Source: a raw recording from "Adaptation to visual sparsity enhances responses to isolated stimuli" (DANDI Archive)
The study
The authors image genetically targeted motion-vision neurons in the optic lobe of living, head-fixed Drosophila by two-photon microscopy while the fly views light and dark patterns. They ask whether and how these neurons adapt to stimulus sparsity, that is, whether contrast changes are rare and isolated or dense.

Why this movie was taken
It is one of many recordings across cell types, here Mi1, ON-pathway medulla cells, in a 2-7-day-old female (genotype listed as +;UASGC6f;R19F01). GCaMP6f is brighter when calcium is higher. Top: fluorescence, background-subtracted, fixed contrast. Bottom: difference from each pixel's median in this clip (grey none, white brighter, black dimmer). One optical plane; one minute starting 4.4 min into a 13 min recording. Four raw frames are averaged per frame, about 0.31 s apart at the stated 13 frames/s (the file also carries a conflicting rate of 3). Both panels are smoothed. Stimulus identity and times and the spatial scale are not recorded; the view may be rotated or mirrored. Speckle is photon noise; paired black and white edges may be tissue motion; faint stripes may be stray stimulus light. No bleaching correction. The minute was not chosen for its content and may be uneventful.

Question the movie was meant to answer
Does Mi1 calcium fluorescence change during visual stimulation, and if so where, when and in which direction?

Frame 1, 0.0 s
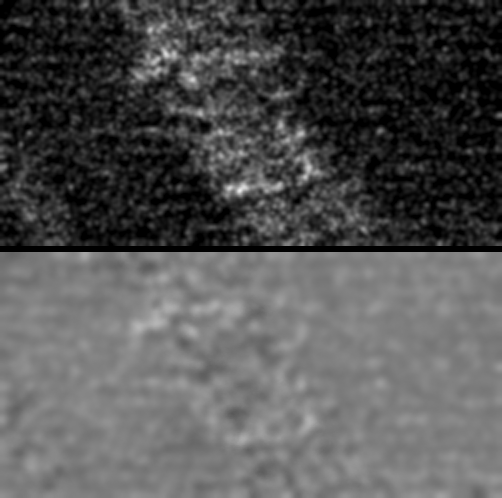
Mi1 neurons are columnar cells of the fly's medulla, about one per column, so each reports roughly one point in visual space. In earlier work, a brightening makes photoreceptors drive L1 to hyperpolarize, L1 releases less inhibitory glutamate, and Mi1 is thereby disinhibited, depolarizes and lets calcium in; GABAergic inhibition helps shape this ON response too, so L1 is the main route rather than the only one (PMC6845231). Mi1 then excites T4, the ON direction-selective cell, through acetylcholine. Its arbors concentrate in medulla layers M1, M5 and M9/10, joined by a thin neurite. The experiment asks whether these calcium responses adapt when contrast changes are rare rather than dense.

Here GCaMP6f labels a patchy, obliquely running strip of neuropil, with brighter clumps at its upper end and along the lower edge of its middle part, separated by dimmer stretches. These are probably layered arbors of several neighbouring Mi1 cells, but this plane does not identify the layers or resolve single columns.

The population sits near its typical calcium level for this minute: most of the strip matches its median, with the upper arbors and the lower rim slightly above it. That could be mildly raised calcium, but adjacent dimmer patches suggest that slight tissue displacement or photon noise contributes. One frame cannot show a response to light.

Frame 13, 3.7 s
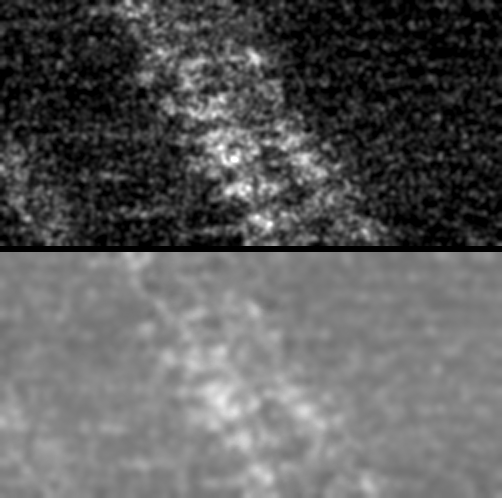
The Mi1 population now carries more calcium along most of the imaged strip. GCaMP6f rises well above its median by 3.7 s, most strongly in the middle arbors and along both flanks. Calcium did not climb steadily to this point. The strip first dimmed, mainly in its middle, around 0.6-1.2 s. From 1.5 to 2.2 s a small group of upper arbors reaching across the strip brightened sharply, with a weaker rise in the middle, then fell back close to baseline before the broad rise, which came within a single 0.3 s step and also reached the separate labelled patch.

The near-uniform sign of this last change, with the tissue-free area beside the strip almost unchanged, argues against simple sideways displacement or stray light, though a shift in depth could contribute. A brightening reaching many columns, relieving Mi1 of inhibition, would probably produce such a shared rise, and the upper event could be a local stimulus crossing fewer columns. Without stimulus times, neither can be called a light response.

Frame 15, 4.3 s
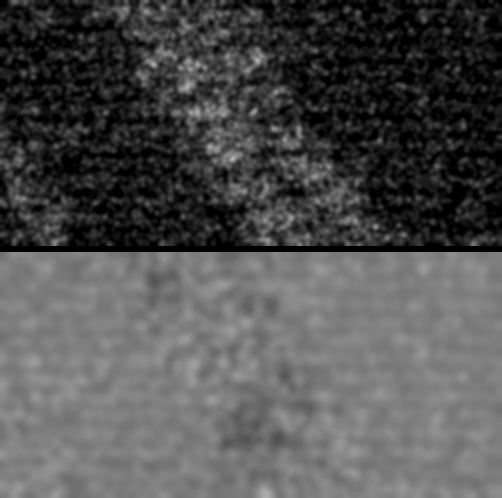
The Mi1 arbors lose their shared calcium rise almost as fast as they gained it. By 4.0 s GCaMP6f has already dropped along most of the strip, with the middle arbors and a small spot on the opposite flank staying raised longest. By 4.3 s most of the strip is back near its median, and a patch of arbors just below the middle is under it.

A fall over about 0.6 s is compatible with GCaMP6f's own decay after calcium entry stops, so Mi1's voltage may have fallen sooner. In other work, Mi1 calcium peaks at light onset, settles to a lower plateau while the light stays on, and returns to baseline when it goes off (PMC13211874). A complete return therefore fits a brief brightening better than a maintained one, with darkening restoring glutamate release from L1 and inhibiting Mi1 through chloride channels. Renewed inhibition could also explain the local dip. The dip is patchy, however, and the arbors look slightly sheared at 4.0 s, so tissue movement or a depth shift probably contributes to part of this change. One rise and fall says nothing yet about adaptation.

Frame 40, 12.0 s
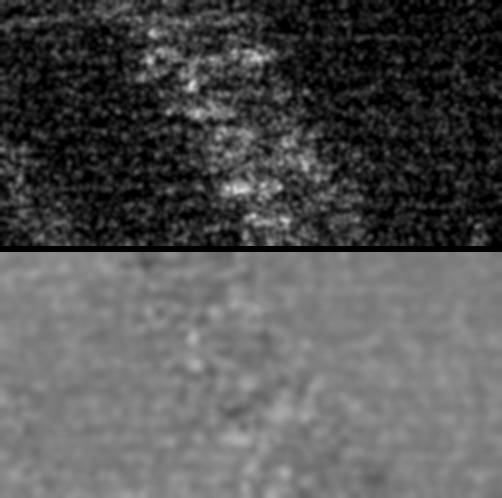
Mi1 calcium activity has become local: instead of the whole strip rising together, small groups of arbors in its lower middle rise at different moments. By 5.5 s the band that had dipped below its median at 4.3 s is bright, along with a spot across the strip from it. This pair weakens by 6.8 s, is strong again at 8.0 s, and at 9.5 s the band dominates while the upper arbors sit slightly low. By 10.8 s the rise includes the arbors just above, and by 12.0 s most have returned near median, with only modest, patchy excess left.

Because opposite flanks often brighten together, position along the strip may represent neighbouring columns, and the flanks two arbor layers of the same cells. Small or patterned ON contrast would probably drive such column-restricted calcium. Tissue shift likely adds the fine light-dark pairing, notably at 12.0 s, but explains the stronger, mostly single-signed rises less well. Their link to the stimulus remains untested.

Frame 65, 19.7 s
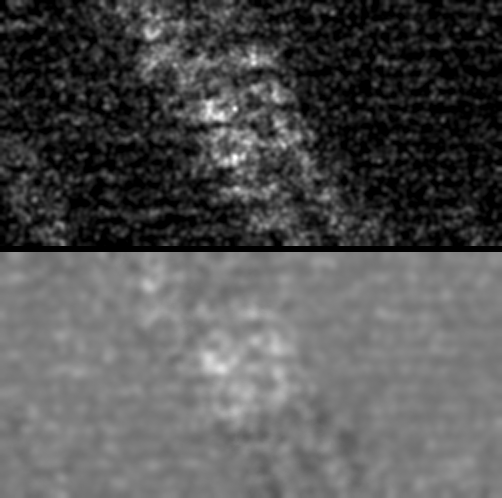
Mi1 calcium rises in one part of the strip at a time, and the active site jumps. At 13.2-13.5 s the lower-middle arbors and their partners across the strip are raised, and by 14.5 s that rise is gone. At 16.0 s a narrow band of upper arbors spanning the strip brightens, and part of it stays raised through 18.5 s while the middle sinks below its median; the lower-middle arbors flicker up briefly at 17.5-17.8 s. Then, in a single 0.3 s step, the middle arbors brighten strongly on both flanks at 19.4 s, with a weaker rise at the upper end. By 19.7 s this rise is already shrinking while the lower arbors stay low.

These cross-strip bands strengthen the idea that neighbouring columns lie along the strip, each with arbors on both flanks. Local ON contrast falling on different columns would probably produce this; the order shows no steady sweep. The dips beside active bands could reflect darkening or Mi1's antagonistic surround, known from other work. Tissue shift may contribute to the dips, but poorly explains the broad, single-signed rise at 19.4 s.

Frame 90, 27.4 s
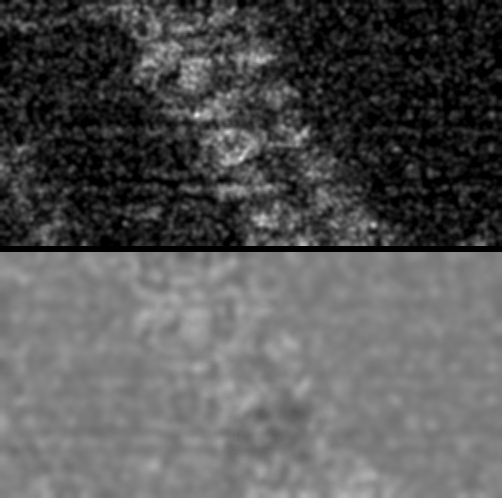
The middle Mi1 arbors lose their strong calcium rise within about 0.6 s, and then one small unit fires on its own. By 20.3 s the middle is back near its median, and the lower-middle arbors lie below theirs from 20.0 to 21.2 s. At 21.2 s a ring-like middle arbor, only faintly visible a frame earlier, brightens sharply together with a partner on the opposite flank and a bridge between them. It fades over the next 0.6 s as the lower-middle arbors rise. The middle and lower arbors are mildly raised at 22.5-23.7 s, the lowest arbors dominate at 24.3-24.9 s, and a weaker rise spans most of the strip at 26.2-26.5 s. By 27.4 s the upper and lowest arbors are mildly raised, but a lower-middle band is below its median.

The sharp edges of the 21.2 s event, with neighbours low, fit local ON contrast on one or a few columns. The ring and its partner are probably two arbor layers of one column, the ring seen in cross-section. The adjacent dips are probably darkening or surround inhibition, though movement could produce lows this small. Activity then moves from middle to lowest arbors, but the mild return near 23.4 s argues against one steady sweep, and the smaller later rises do not show adaptation.

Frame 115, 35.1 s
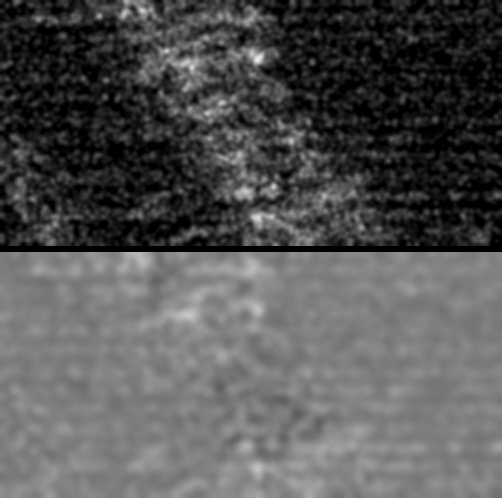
Mi1 calcium alternates between mild lows shared along the strip and brief rises in a few arbors. A weak rise at 28.6 s is strongest in the lower half by 29.2 s, and gives way by 29.8 s to a slight dip along most of the strip. The upper arbors rise for a moment at 30.2 s. At 30.8 s the ring-like arbor brightens sharply, peaks at 31.1 s with its partner across the strip, and is already fading at 31.4 s while the upper arbors stay near median. It is gone by 32.3 s, and the strip dips again at 33.8 s after a faint general recovery. By 35.1 s the upper arbors are raised on both flanks while the lower middle is slightly low.

This is the same ring and the same cross-strip partner that rose at 21.2 s, so the pair behaves as a unit that can be driven apart from its neighbours, probably by local ON contrast on one or a few columns. The shared dips could reflect darkening and renewed L1 inhibition, but they are faint enough for a depth shift. Motion shear probably contributes at 35.1 s. Differing sites and unknown stimuli still prevent any test of adaptation.

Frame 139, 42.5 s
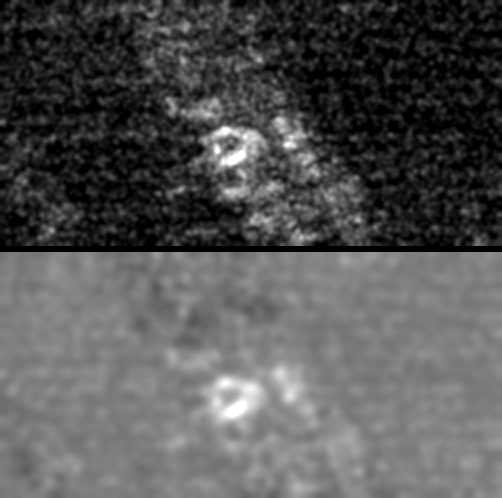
Mi1 calcium rises steeply in what is probably a single column or a small cluster, the strongest local event so far. The population is near its median at 36.3 s, but one frame later, at 36.6 s, nearly the whole strip rises, about as strongly as at 3.7 s. The rise then breaks up: upper arbors and the hook below them at 37.2 s, lower-middle and lowest arbors at 37.5 s, and little but the lowest arbors by 38.8 s. A weaker rise passes through the lower half at 40.3-40.6 s. Then the ring-shaped middle arbor and its partner begin to brighten at 42.2 s, and by 42.5 s the ring is intensely bright.

This is the ring that rose at 21.2 and 31.1 s, and its shape was visible beforehand, so calcium entry explains its brightening better than tissue shift. A second, dimmer ring lies just below it. The two are probably neighbouring columns' arbors, driven separately, with unlabelled neurites filling their centres. The rise across the strip fits a second arbor layer of the same cell.

Local ON contrast probably disinhibits this column, in part through L1. The upper arbors fall below their median, which could be darkening or surround inhibition. Stimulus timing remains unknown.

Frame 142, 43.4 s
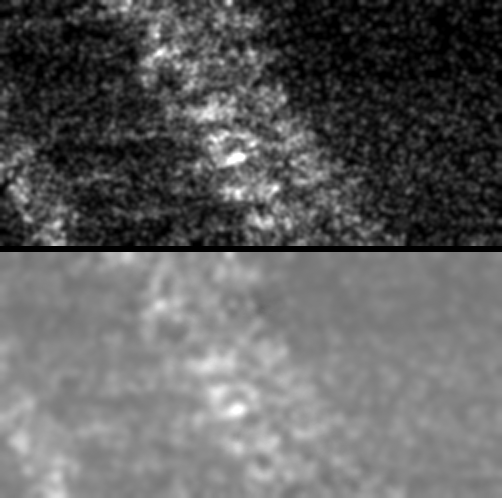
The calcium rise in the single Mi1 column peaks and starts to fade, and a weaker rise spreads to many others. The ring-shaped arbor is brightest at 42.8 s and has lost roughly a third of its excess by 43.1 s, a pace compatible with GCaMP6f's own decay after calcium entry slows. Its lower rim remains brightest, probably a thicker or more densely labelled part of the arbor. At 42.8 and 43.1 s a labelled bridge joins the ring to the active arbors across the strip, supporting the idea that both belong to one cell, although motion shear could distort it.

The upper arbors, still below their median at 43.1 s, rise above it by 43.4 s, together with the band above the ring and a separate labelled patch beyond the strip, possibly another Mi1 layer. The display probably changed just before this: the faint regular stripes of stray light present from the start of the clip are gone by 42.8 s, and photon noise over the tissue-free side falls to about half and then recovers at 43.4 s. Light returning over many columns could therefore have recruited them together. The lift over tissue-free areas is much smaller than the arbors' rise, so stray light does not account for it, but the tissue also shifts slightly at 43.4 s and a depth change could contribute.

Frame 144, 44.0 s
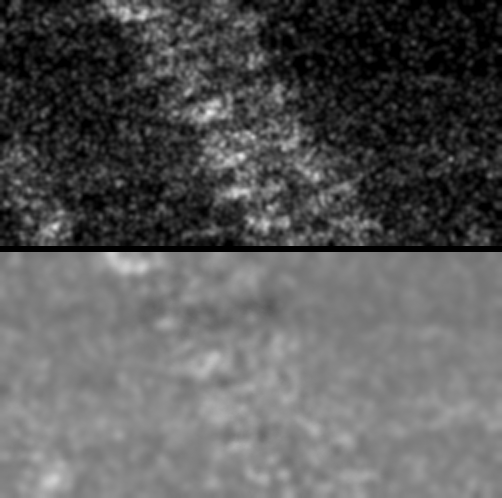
The Mi1 population gives up its shared calcium rise within about 0.6 s, and the ring-shaped column largely completes its own decay. The upper arbors lose most of their excess by 43.7 s and sit slightly below their median on both flanks by 44.0 s. The ring is dimmer at 43.7 s and close to its median by 44.0 s, about 1.5 s after it was first seen intensely bright. That course is compatible with a brief depolarization followed by calcium clearance and GCaMP6f decay.

The band just above the ring stays modestly raised, so recovery is uneven between arbors, and those columns were probably driven later or for longer. The strip's uppermost edge is also bright, but the tissue has shifted slightly since 43.1 s, mostly at the upper end, so this is probably an arbor brought into view. The low upper arbors could reflect darkening and renewed L1 inhibition, but rippled arbor outlines at 43.7 s point to movement, and a faint lift over tissue-free areas then makes small differences less trustworthy. As at 4.3 s, the broad rise was brief, but without stimulus times that is not evidence of adaptation.

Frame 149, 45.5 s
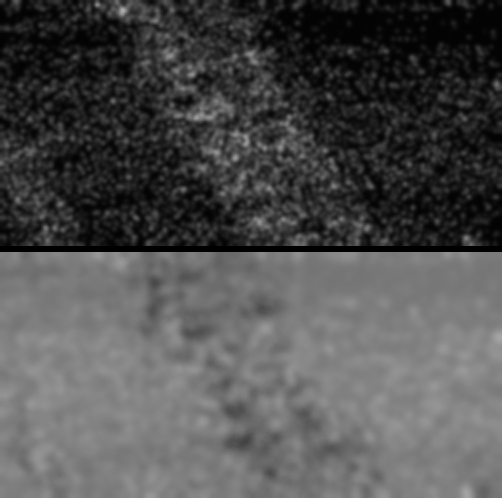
The Mi1 population moves from a last calcium rise into the most extensive low so far. At 44.3 s GCaMP6f brightens again along much of the strip, most clearly along the ring-shaped arbor's lower rim and in a line reaching the opposite flank. At 44.6 s the ring and its cross-strip partner are still raised, so the decay noted at 44.0 s was interrupted. This is probably a second, weaker drive, although the tissue is more displaced at 44.3 s than at any earlier time and movement could exaggerate it.

The arbors just below the ring dip first, and the lower strip follows by 44.9 s. By 45.5 s patches on both flanks, from the upper arbors to the lower ones, lie below their median. Photon noise over the tissue-free side, a rough gauge of stray display light, falls to about half between 44.9 and 45.2 s, just before this, so widespread darkening is a good candidate: L1 releases more glutamate, and Mi1's resting calcium falls. In other work, activating L1 does lower Mi1 calcium (PMC6079023). A post-excitation undershoot is also possible. The tissue settles slightly displaced from where it lay before 43 s, which adds fine dark patches. Allowing for that sideways shift leaves the low in place, but a depth shift could still contribute.

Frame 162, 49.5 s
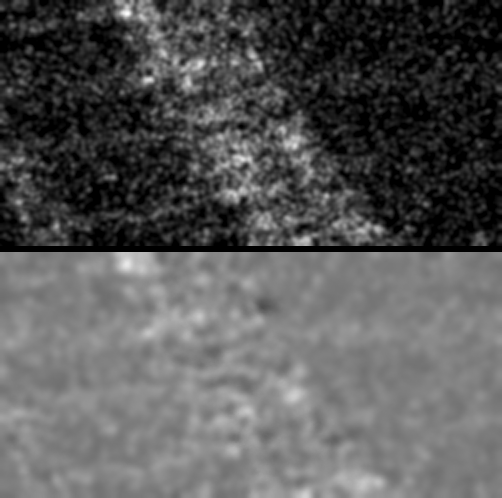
The Mi1 population stays mostly in its low-calcium state for about another 3.5 s, with one partial recovery, then leaves it in a single 0.3 s step. GCaMP6f remains below its median on both flanks through 47.4 s, when the low is deepest. From 48.0 to 48.6 s most arbors above the lower middle come back close to their median, but by 48.9 s much of the strip is low again. By 49.5 s calcium rises in the upper and middle arbors and in the lowest ones, while a small upper patch on the opposite flank stays low.

The stray light over the tissue-free side now varies from frame to frame, and its timing fits an ON response. Judged by photon noise, it is mostly weak from 45.2 to 47.4 s, jumps at 47.7 s, one frame before the partial recovery, and jumps again at 49.2 s, one frame before the rise at 49.5 s. Darkening with sustained L1 inhibition, relieved by each brightening, is therefore probable. The low persists whether the surroundings are lifted or not, so background subtraction alone does not create it. The sharp-edged lift at 47.4 s is probably a change in display light partway through the scan. A depth shift could still contribute to the low, and the bright uppermost edge is probably displaced tissue.

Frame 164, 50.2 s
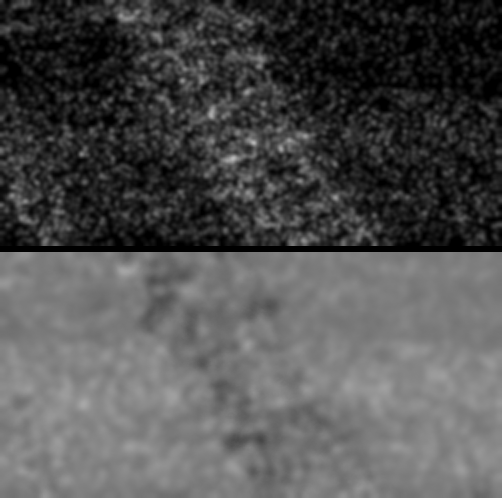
The Mi1 population loses its calcium rise almost at once and drops back into a low, so what looked at 49.5 s like the end of that low was only a brief interruption. GCaMP6f is patchy and near its median by 49.8 s, with the upper arbors already starting to dip. By 50.2 s an almost continuous line of arbors along one flank, from upper to lower-middle, lies below its median, with weaker dips on the opposite flank.

A short ON drive followed by renewed L1 inhibition would probably do this, the fall being compatible with GCaMP6f decay. Photon noise over the tissue-free side again points to the display: stray light stays high at 49.5 s, drops by about 40 percent at 49.8 s, and the deep low follows one frame later. The low shows both beside the upper arbors, where the surroundings are not lifted, and lower down, where they are, so added background light does not produce it. Surround inhibition remains an alternative if only part of the screen darkened. The arbors also lose their crisp outlines, so a depth shift may contribute.

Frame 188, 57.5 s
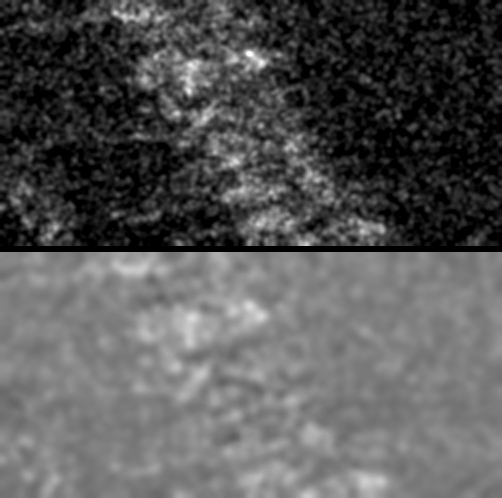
The Mi1 population swings repeatedly between low and near-typical calcium, then begins a strong, uneven rise. GCaMP6f is slightly raised in the upper and middle arbors at 51.1 s, low on both flanks at 52.6 s, near median at 52.9-53.2 s, and low again from 53.5 s with partial recoveries. From 55.7 to 56.9 s the low covers nearly the whole strip, as deep as any before. It breaks at 57.2 s in the upper arbors, and by 57.5 s these are bright on both flanks, with the lowest arbors raised and the middle only back at its median.

These swings follow light. Since 44.3 s the strip's calcium has tracked the stray display light of the frame before, about 0.3 s earlier (rank correlation about 0.7 over some 40 frames), while calcium does not predict the light that follows. Brightening raising Mi1 calcium with a short delay is the ON response expected when inhibition by L1 is lifted, and darkening lets that inhibition return. Movement does not follow the light in this way. What keeps the average level low is less certain: mean stray light over this period is about what it was before 43 s, so surround inhibition by large-field flicker or a small depth shift could add to it. The strong final rise argues against bleaching.

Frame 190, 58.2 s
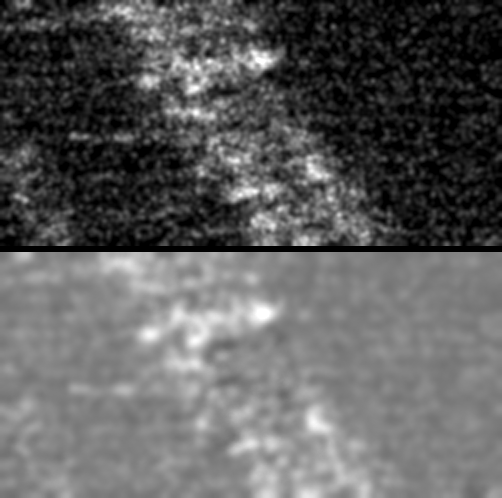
The Mi1 population renews and strengthens its calcium rise after a brief sag. At 57.8 s the upper arbors keep only part of their excess and the middle sits slightly below or near its median. Within about 0.3 s, GCaMP6f climbs steeply in a band of upper arbors crossing the strip from flank to flank. The lower-middle and lowest arbors rise too, most sharply at one spot on a flank, while the centre between the groups rises least.

This is probably a second ON drive, relieving inhibition of two groups of columns, with weaker drive or surround inhibition between them. The display probably changed again just before it: the regular stripes of stray light, absent since 42.8 s, return at 57.8 s, and photon noise shows a drop in light in that same frame, which could explain the sag. The continuous upper band supports the reading that one column's arbors span both flanks. Tissue position hardly changes, so movement explains the concentrated rises poorly. A thin process beside the strip also brightens. It lies where a faint line ran earlier in the minute, from the strip toward the separate patch, so it is probably a Mi1 neurite joining two layers.

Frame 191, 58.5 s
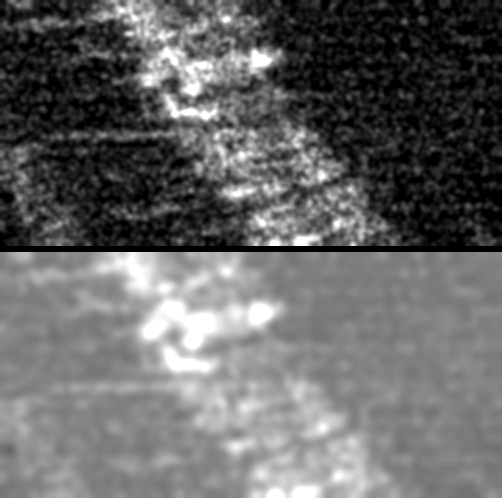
The Mi1 population is still loading calcium: the rise that began by 58.2 s deepens and spreads within 0.3 s to essentially the whole strip. GCaMP6f climbs most in the upper arbors along one flank, where several clumps and a hook-shaped arbor below them become intensely bright around a dim gap. Their partner on the opposite flank stays strongly raised, and the uppermost edge and lowest arbors climb too. The centre, which lagged at 58.2 s, is now well above its median, at a little over half the upper arbors' excess, while the sharp lower-flank spot weakens. Averaged along the strip, the rise is already about twice any seen before 58 s.

Continued ON drive, strongest in the upper columns, would probably do this, with calcium still entering faster than it is cleared. The centre's later rise suggests that drive reached it later or that surround inhibition eased. Arbor outlines are crisper, so a depth shift may add to the broad rise, but it hardly explains the concentrated upper gain. The thin process beside the strip brightens along more of its length, as a Mi1 neurite between layers would if calcium or indicator signal rose throughout these cells; the tissue-free side stays at its median, which argues against stray light.

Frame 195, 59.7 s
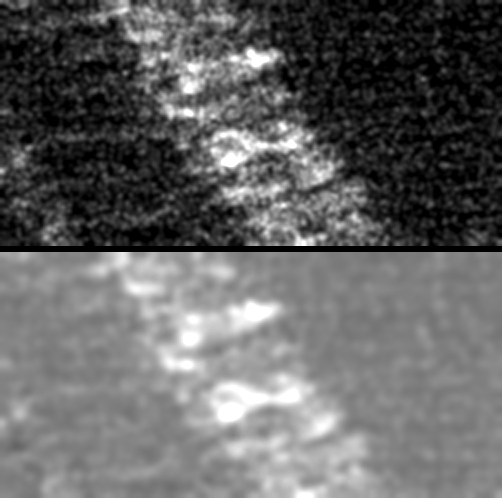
Mi1 calcium stays high along the strip while its peak moves from the upper columns to the middle ones. The population is at its highest of the minute at 58.8 s. Upper arbors on one flank and the hook below them then lose about half their excess by 59.4 s, a pace compatible with GCaMP6f decay after drive weakens. The middle does not start late: the ring-shaped arbor is already strongly bright at 58.8 s, holds through 59.4 s, and is a little higher at 59.7 s, when its bridge to the cross-strip partner becomes intense and the two stand out from their surroundings. This is probably the column active near 42.5 s, and the repeated bridge strengthens the one-cell reading.

ON drive that lasted longer or was renewed in the middle columns would probably cause this change of balance, but the upper opposite-flank spot also recovers by 59.7 s, so a clean sweep is unproven. Shear at 59.1 s distorts outlines without explaining the ring's persistence. The thin neurite beside the strip is seen bending toward the separate patch, so the patch is probably another arbor layer of these cells. A sequence this short, with the stimulus unidentified, does not test adaptation.

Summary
Mi1 neurons give each medulla column an ON signal: in other work, brightening relieves inhibition driven largely by L1's glutamate, calcium enters Mi1, and T4 is excited. For the first 42.5 s the population hovered around its typical level with two kinds of activity. Broad rises reached most of the strip within one 0.3 s step, at 3.7 and 36.6 s, and soon faded. Local rises jumped between groups of arbors: the lower middle from 4.9 to 13.8 s, the middle at 19.4 s, and one ring-shaped arbor with its cross-strip partner at 21.2, 31.1 and 42.8 s. Bands often brightened across both flanks, so neighbouring columns probably lie along the strip. At 42.8 s the regular stripes of stray light vanished. After another broad rise at 43.4 s, calcium was mostly low from 45.2 to 56.9 s, with short recoveries. The stripes returned at 57.8 s, and calcium then rose along the whole strip to nearly three times the size of any earlier broad rise, with the ring and its bridge intensely bright at 59.7 s.

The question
Largely yes. Mi1 fluorescence clearly changes, in both directions. Local rises are concentrated, recur in the same arbors, and exceed what tissue shift easily produces. The best evidence for a visual response comes from 44.3 to 57 s: stray display light, judged from photon noise over the tissue-free side, fluctuated from frame to frame, and calcium along the strip rose about 0.3 s after brighter frames and fell after dimmer ones (rank correlation about 0.7). That is the ON sign, reached through an indirect measure of light. The large changes near 43 and 58 s also coincide with changes in the stray-light pattern. The local events before 42.5 s have no such marker and remain unassigned. The long low is partly open to depth movement, because the tissue shifted slightly at 43.4 s and stayed shifted, although the strong final rise occurred in that same position. The clip cannot give precise latency or measure adaptation.

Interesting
First, the ring, its cross-strip partner and the bridge between them lit up together at 21.2, 31.1 and near 42.8 s, and again within the final rise. They could be one Mi1 cell wrapped around unlabelled neurites of its column. I am fairly confident of a shared unit, less of a single cell; sparse labelling with a column marker would test it.

Second, calcium stayed mostly below its median for about 12 s while display light flickered. Mi1 may hold tonic calcium that inhibition can lower; activating L1 does lower Mi1 calcium (PMC6079023). Mean stray light was not reduced, so large-field surround inhibition is an alternative to simple darkening. Confidence is moderate for the flicker response and lower for the sustained low; known flicker with a calcium-insensitive red marker would separate these from movement.

Third, the rise after this interval was far larger than any before 42.5 s, under stray light with similar stripes. That could be recovered or increased sensitivity, which bears on adaptation, or simply a stronger stimulus or a better focal position. Confidence is low; repeating one identical ON step before and after the flicker would distinguish them.

